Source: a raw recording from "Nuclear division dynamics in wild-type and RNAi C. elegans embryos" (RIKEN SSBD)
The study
A collection of 3D time-lapse recordings of early C. elegans embryos, either wild type (N2) or with one gene silenced by RNAi, made to measure nuclear division dynamics.

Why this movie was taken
It is one recording of many, and nobody chose it for what it shows, so it may be uneventful. It films one embryo after RNAi of C34C12.8; the record does not say what this gene does or how well it was silenced. Imaging is label-free DIC, so there are no fluorescent markers and grey levels do not report any particular molecule. The six panels are six focal planes of the same embryo, 3.5 µm apart, in reading order, so a nucleus can pass from one panel to the next. Scale 0.158 µm per pixel. There are 172 frames, 40 s apart, from 0 to 114.0 min; this clock is not time since fertilisation, which is not recorded. Anterior is not marked. Each frame was shrunk and divided by its median brightness, so overall brightness changes over time cannot be read. In this copy 135 frames are missing and black, leaving about 37 usable, so events can fall in the gaps.

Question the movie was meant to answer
When and where do nuclei divide in an early embryo after C34C12.8 RNAi, and does this differ from wild type?

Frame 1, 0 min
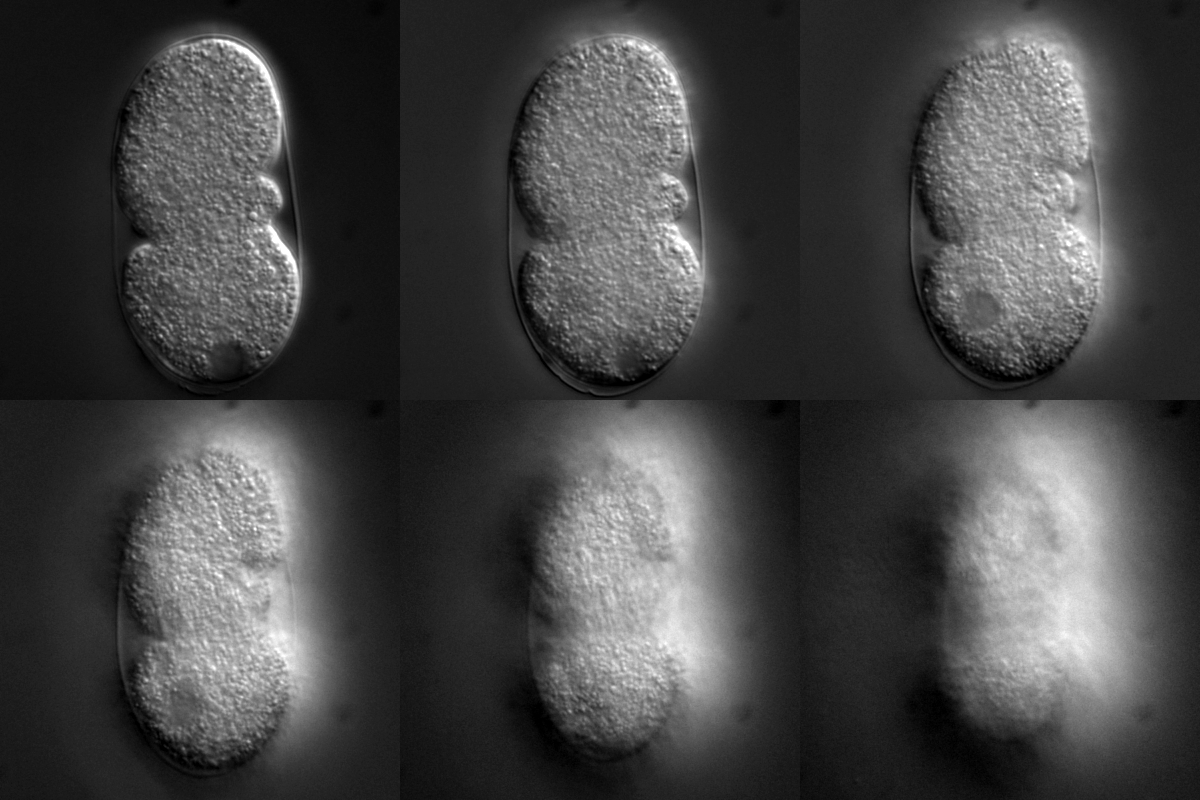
This is a one-cell *C. elegans* embryo inside its eggshell, apparently polarising before its first mitosis. Normally, the sperm-derived centrosomes set up the posterior pole, and actomyosin flows toward the anterior, helping to sort the PAR proteins into opposing cortical domains. The maternal pronucleus then travels along microtubules to the paternal one. The pair centres and rotates, and an off-centre spindle divides the zygote into a larger AB and a smaller P1, whose later divisions are asynchronous. The experiment asks whether depleting C34C12.8 changes the timing or position of these divisions.

The cortex is contracting strongly now: a deep waist pinches the zygote, with a cytoplasm-filled lobe bulging beside it. This is most likely the pseudocleavage furrow, a transient product of actomyosin contraction, because both visible nuclei lie on the same side of it, whereas cytokinesis would separate them. They appear as smooth areas that exclude yolk granules, one against the lower pole and one deeper and closer to the waist. The polar one is probably the paternal pronucleus, making that end posterior, and the other the maternal pronucleus arriving. Their parentage is inferred, and a waist this deep can occur in wild type, so no RNAi effect can be claimed.

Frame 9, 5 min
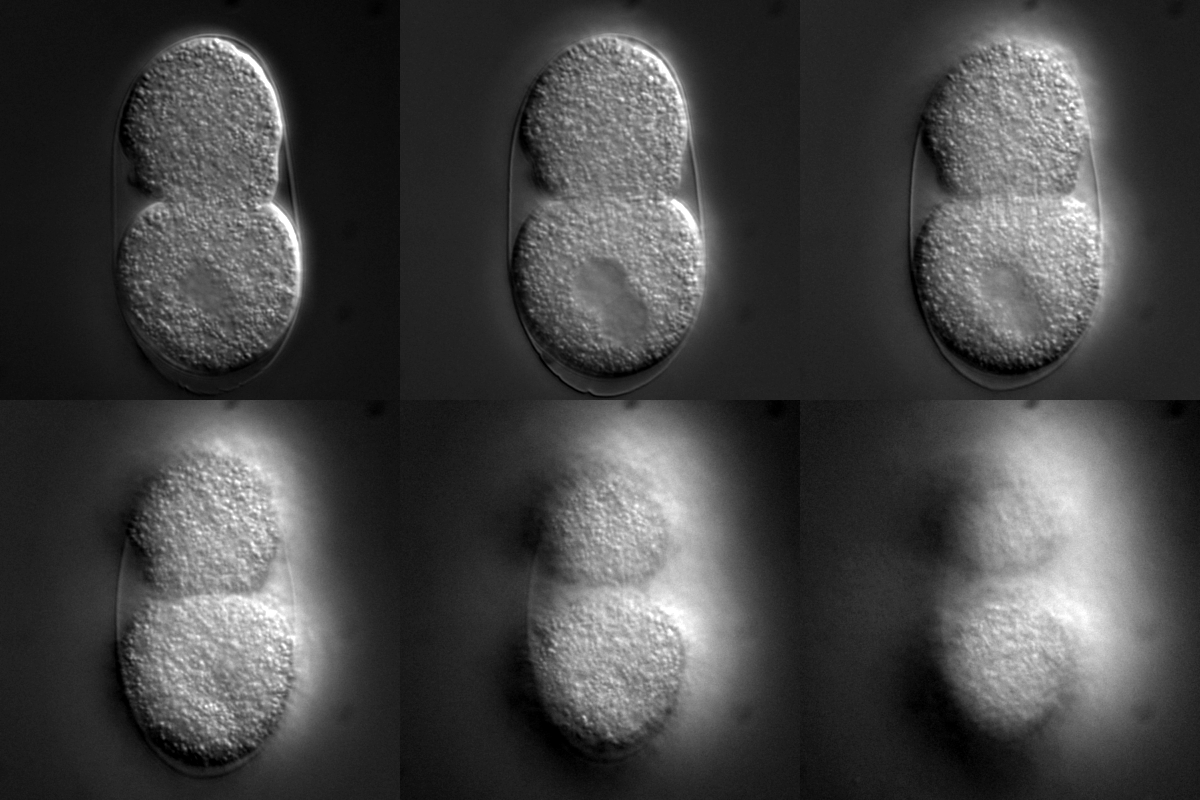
The two pronuclei have most likely met within the presumed posterior half. The polar site is now empty, and a single oblong, granule-free zone, roughly the size of two pronuclei together, lies obliquely near that half's centre. In wild type, dynein pulls the maternal pronucleus along the paternal centrosomes' microtubules, and the joined pair then centres and rotates. Neither step is resolved here, nor is the boundary between the nuclei, so early envelope breakdown or spindle formation cannot be excluded.

The cortex has not relaxed. The waist has shifted several micrometres away from the presumed posterior pole and cuts more clearly between the halves in the outer focal planes, while granular cytoplasm still bridges them centrally. The side lobe has disappeared, and the posterior surface has withdrawn from the eggshell. This fits anteriorly directed actomyosin flow. With all visible nuclear material still on one side, pseudocleavage remains the best reading. The furrow is strikingly deep, but one embryo cannot tie that to C34C12.8.

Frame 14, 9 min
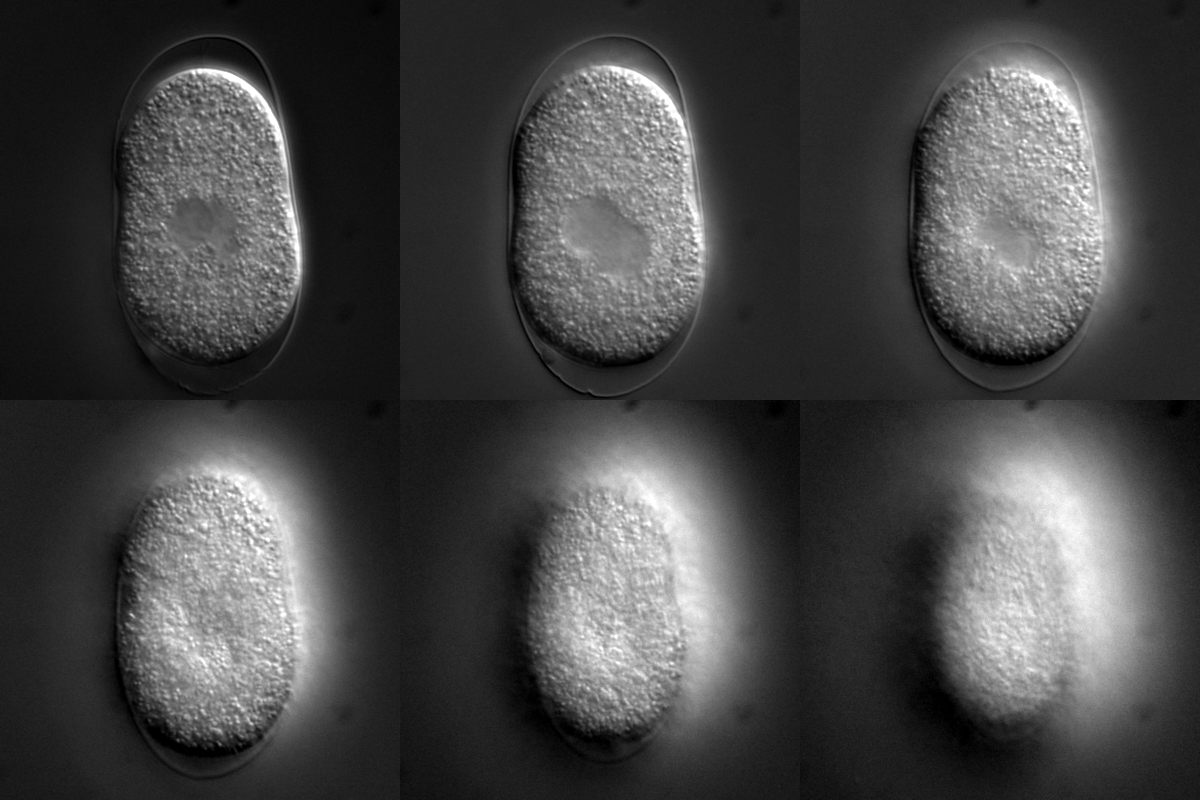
The pseudocleavage furrow has relaxed completely and the zygote is a single cell again, so the earlier constriction was not cytokinesis. No membrane separates the former halves, and only a faint inward curve remains along the flanks. The anterior surface has drawn back from the eggshell, leaving fluid at both ends. Cortical contractility has probably fallen as polarity moves from establishment to maintenance.

Meanwhile the joined pronuclei have moved about 8 µm anteriorly and now lie just posterior to the cell's middle. Microtubules and dynein normally drive this centration. The line through the pair has also turned more crosswise, with the two nuclei still offset in depth. Because the centrosomes usually sit at the junction, on an axis perpendicular to that line, this turn would bring the spindle axis toward the long axis, though I cannot resolve the centrosomes. No spindle or separated chromosomes are visible. Centration and rotation look ordinary so far, giving no evidence of an RNAi defect.

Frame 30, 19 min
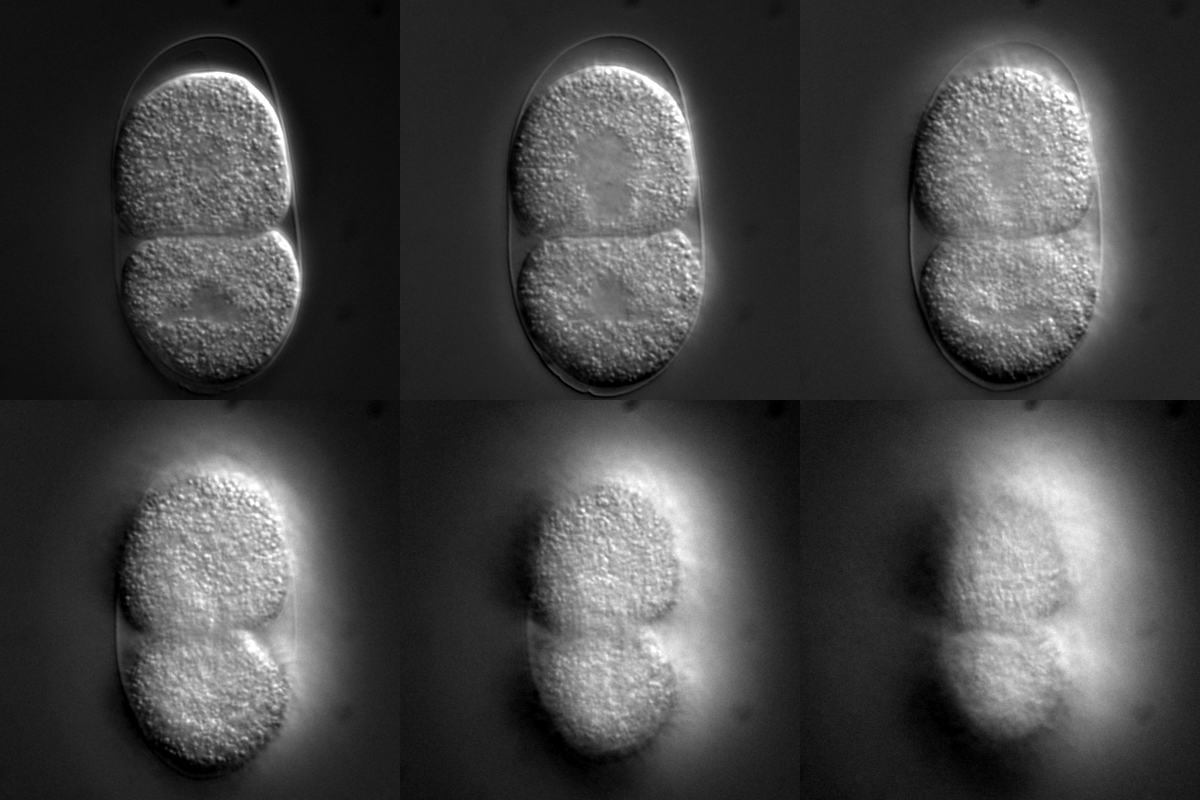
The zygote has entered and completed its first mitosis, becoming a two-cell embryo. By 10 min the joined pronuclei had reached the cell's middle, lying almost crosswise. By 11 min their smooth outlines had given way to a smaller, ragged zone drawn out along the long axis, so the envelopes had probably broken down and a lengthwise spindle was assembling. Anaphase and furrowing fell in the gap that follows. Now a boundary crosses every focal plane and each daughter has its own granule-free zone.

The upper cell is longer along the axis, about 27 versus 22 µm, so it is probably AB and the lower one P1, supporting the earlier choice of posterior pole. In wild type, PAR polarity gives stronger posterior cortical pulling through GPR-1/2, LIN-5 and dynein, shifting the spindle and hence the furrow.

The clear zones lack crisp nuclear outlines, so they probably contain centrosomal cytoplasm and re-forming nuclei. AB's is broad and elongated; P1's is flattened crosswise, resembling the posterior centrosome's normal flattening at telophase. Early interphase is also possible. Nothing here indicates failed division after C34C12.8 RNAi.

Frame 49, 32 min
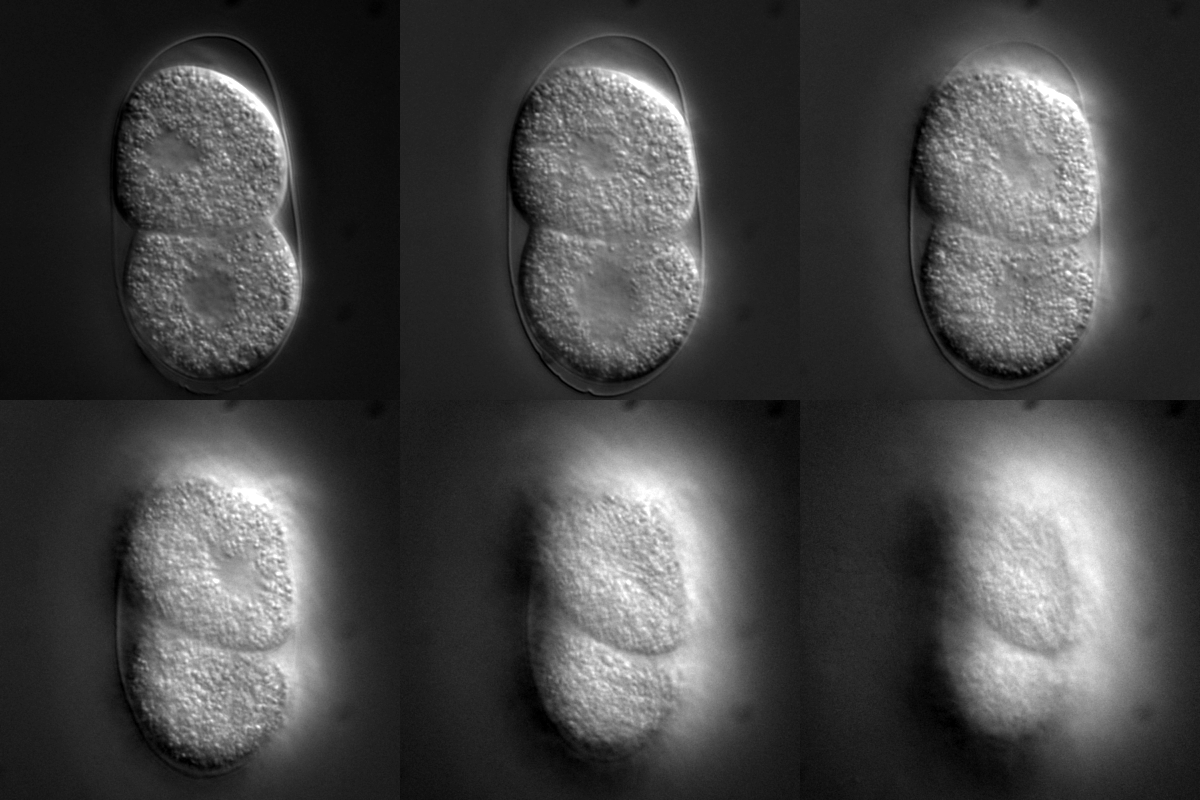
AB has entered mitosis ahead of P1, the asynchrony expected in wild type. Both daughters first rebuilt distinct, rounded nuclei in interphase. AB's single nuclear zone has since given way, within about two minutes, to two smaller granule-free areas on opposite sides of the cell and about three focal planes apart, roughly 16 µm in all. These are most likely the poles of an anaphase spindle lying crosswise and steeply tilted in depth, although the chromosomes are not resolved. AB has also skewed, and its deep boundary with P1 now slants, probably because the elongating spindle pushes the cell against the eggshell.

P1 still has one central clear zone, now blurred and slightly lengthened along the embryo's axis. It has probably reached envelope breakdown or early spindle assembly. In wild type, its delay reflects PAR-dependent differences in cell-cycle regulators, including less PLK-1, plus stronger checkpoint signalling (PMC7859328).

The order and AB's transverse division axis look normal, but the cycle looks slow. AB reached anaphase 20–22 min after the zygote's envelopes broke down, against 15–16 min in three wild-type (N2) embryos from the same collection. A cooler recording could do this as well as the RNAi.

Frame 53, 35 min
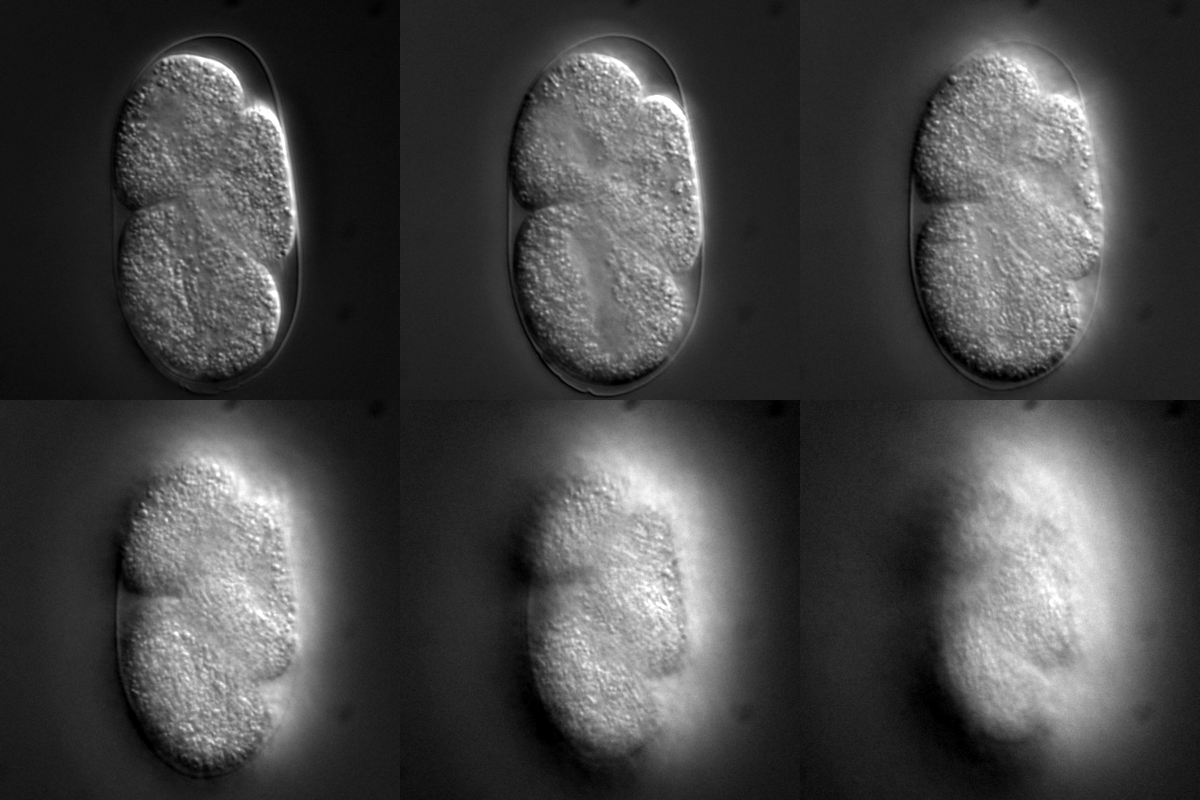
AB is now cleaving, while P1 has followed it into anaphase or early telophase. A sharp furrow notches AB's anterior surface, separating presumptive ABa from ABp; the inner end of their boundary is not resolved, so cytokinesis may be incomplete. This supports the reading of AB's paired clear areas at 32 min as spindle poles.

ABp has slid posteriorly along one flank, and P1 has tilted into the space on the other. In wild type, spindle elongation inside the confining eggshell helps skew the AB daughters this way. The arrangement predicts dorsal on ABp's side and EMS forming opposite, though those fates are inferred.

P1's compact clear zone has stretched to about 20 µm, narrow in the middle and running obliquely along the embryo's long axis. Pole separation by cortical pulling and spindle elongation probably produced it; P1 shows no clear furrow yet. The lag behind AB, at most about 3 min, and the roughly perpendicular spindles fit wild type, where P1 divides about 2 min after AB (PMC7859328). The slow first interval has therefore left the relative order of the two cells intact.

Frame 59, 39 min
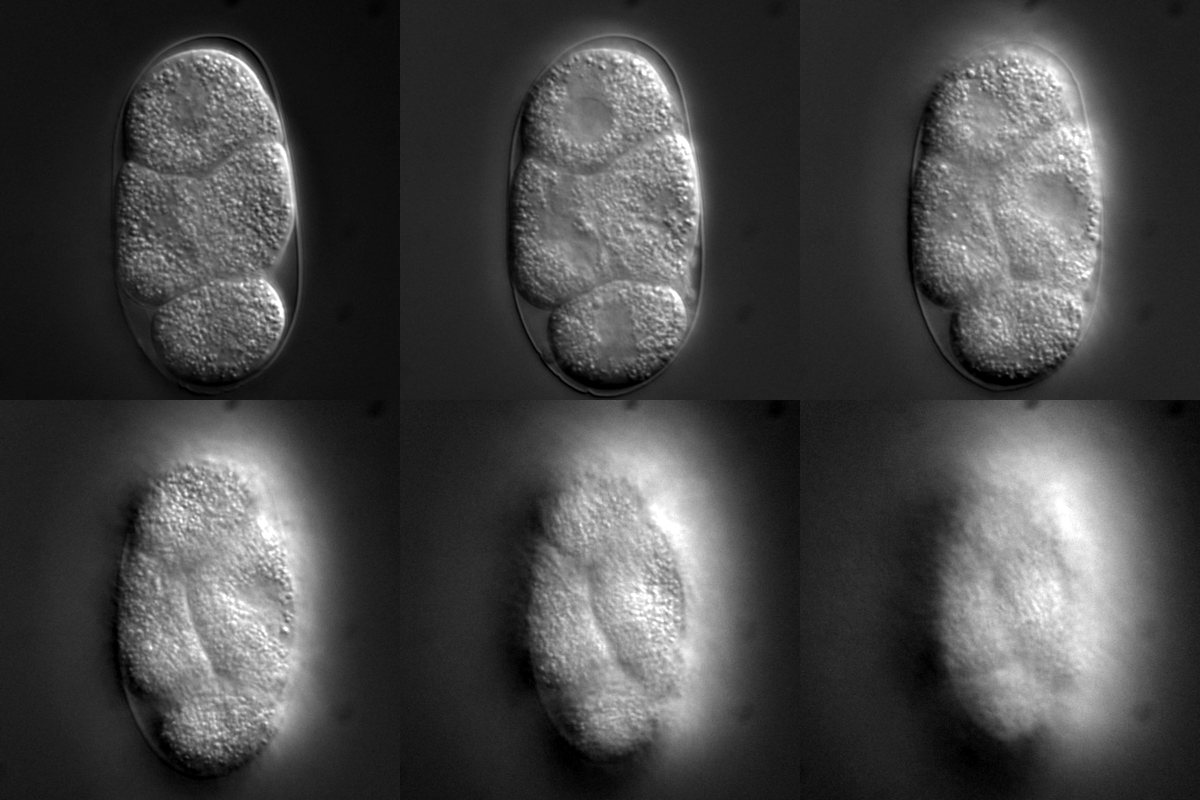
P1 has now divided and AB has finished cleaving, giving the four-cell embryo: ABa at the anterior, P2 at the posterior, and EMS and ABp side by side between them. P1's furrow has cut off a small P2, about 21 µm across and 14 µm along the embryo's axis, from a visibly larger EMS. In wild type, PAR polarity and uneven cortical pulling displace P1's spindle in the same way.

ABa's rounded, sharply outlined nucleus shows that its envelope has re-formed and it has entered interphase. A smooth nuclear zone is also visible in ABp. Those of EMS and P2 are less crisp, probably because they left mitosis later.

ABp and EMS meet along an oblique boundary in the deeper planes, completing the diamond predicted at 35 min. P2 appears to touch both, the contacts that normally allow APX-1/Notch signalling to ABp and MOM-2/Wnt signalling to EMS; neither signal is visible here. Order, asymmetry and arrangement still match wild type.

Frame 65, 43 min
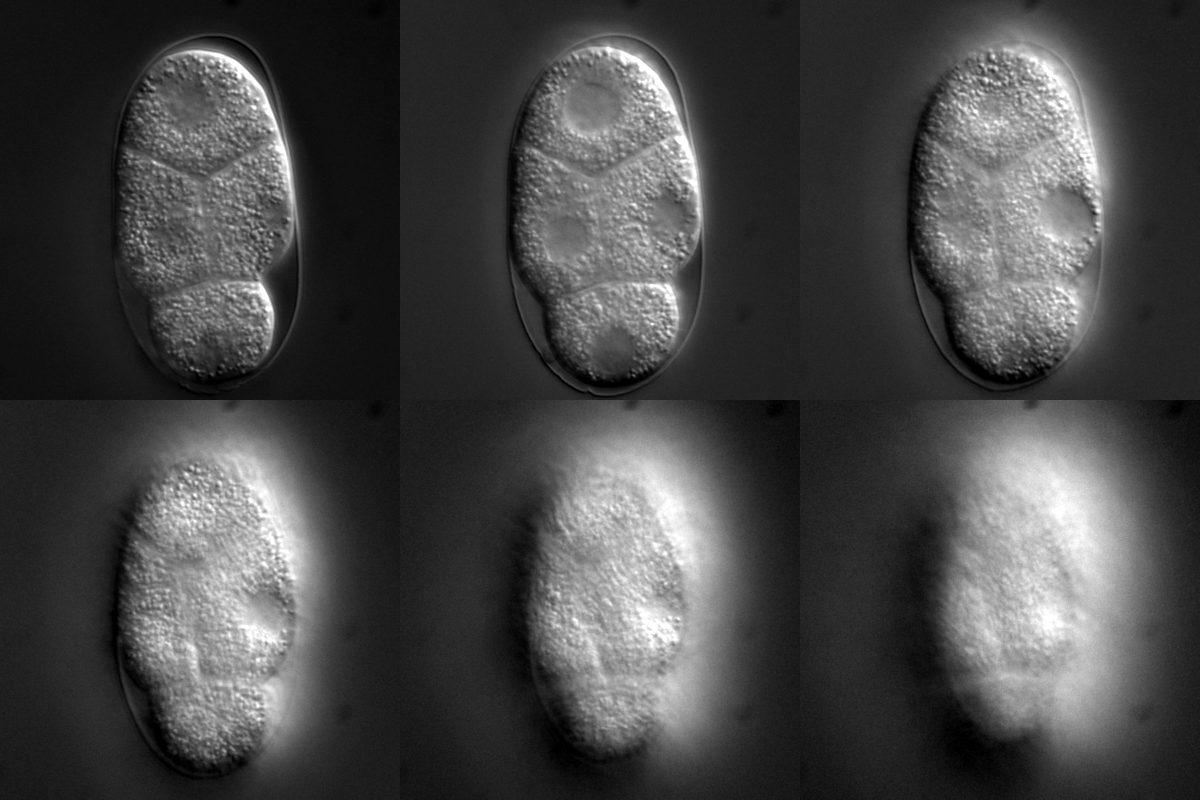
All four cells are now in interphase and rebuilding their nuclei; none has begun another division. EMS and P2, indistinct at 39 min, now have round, yolk-free nuclei about 6 µm across, so their envelopes have probably re-formed. ABa's nucleus has grown from about 7 to nearly 9 µm, as expected when it imports proteins and replicates its DNA. Its lead over the P1 daughters fits AB's earlier exit from mitosis.

P2's nucleus has moved 3–4 µm from the cell's centre toward its posterior side, and ABp's lies against the outer flank. Microtubules and dynein probably position both, and P2's shift may prepare its next asymmetric division, but its centrosomes are not visible.

The cells have also settled against one another: the ABp–EMS boundary has straightened, ABa fits over both as a shallow V, and P2's domed front has flattened. Relaxation of mitotic cortical tension plus adhesion probably explains this. The arrangement still gives no evidence of an RNAi defect. Nor does this moment test the pace: 11 min after AB's anaphase, the AB daughters of N2 embryos are also still in interphase.

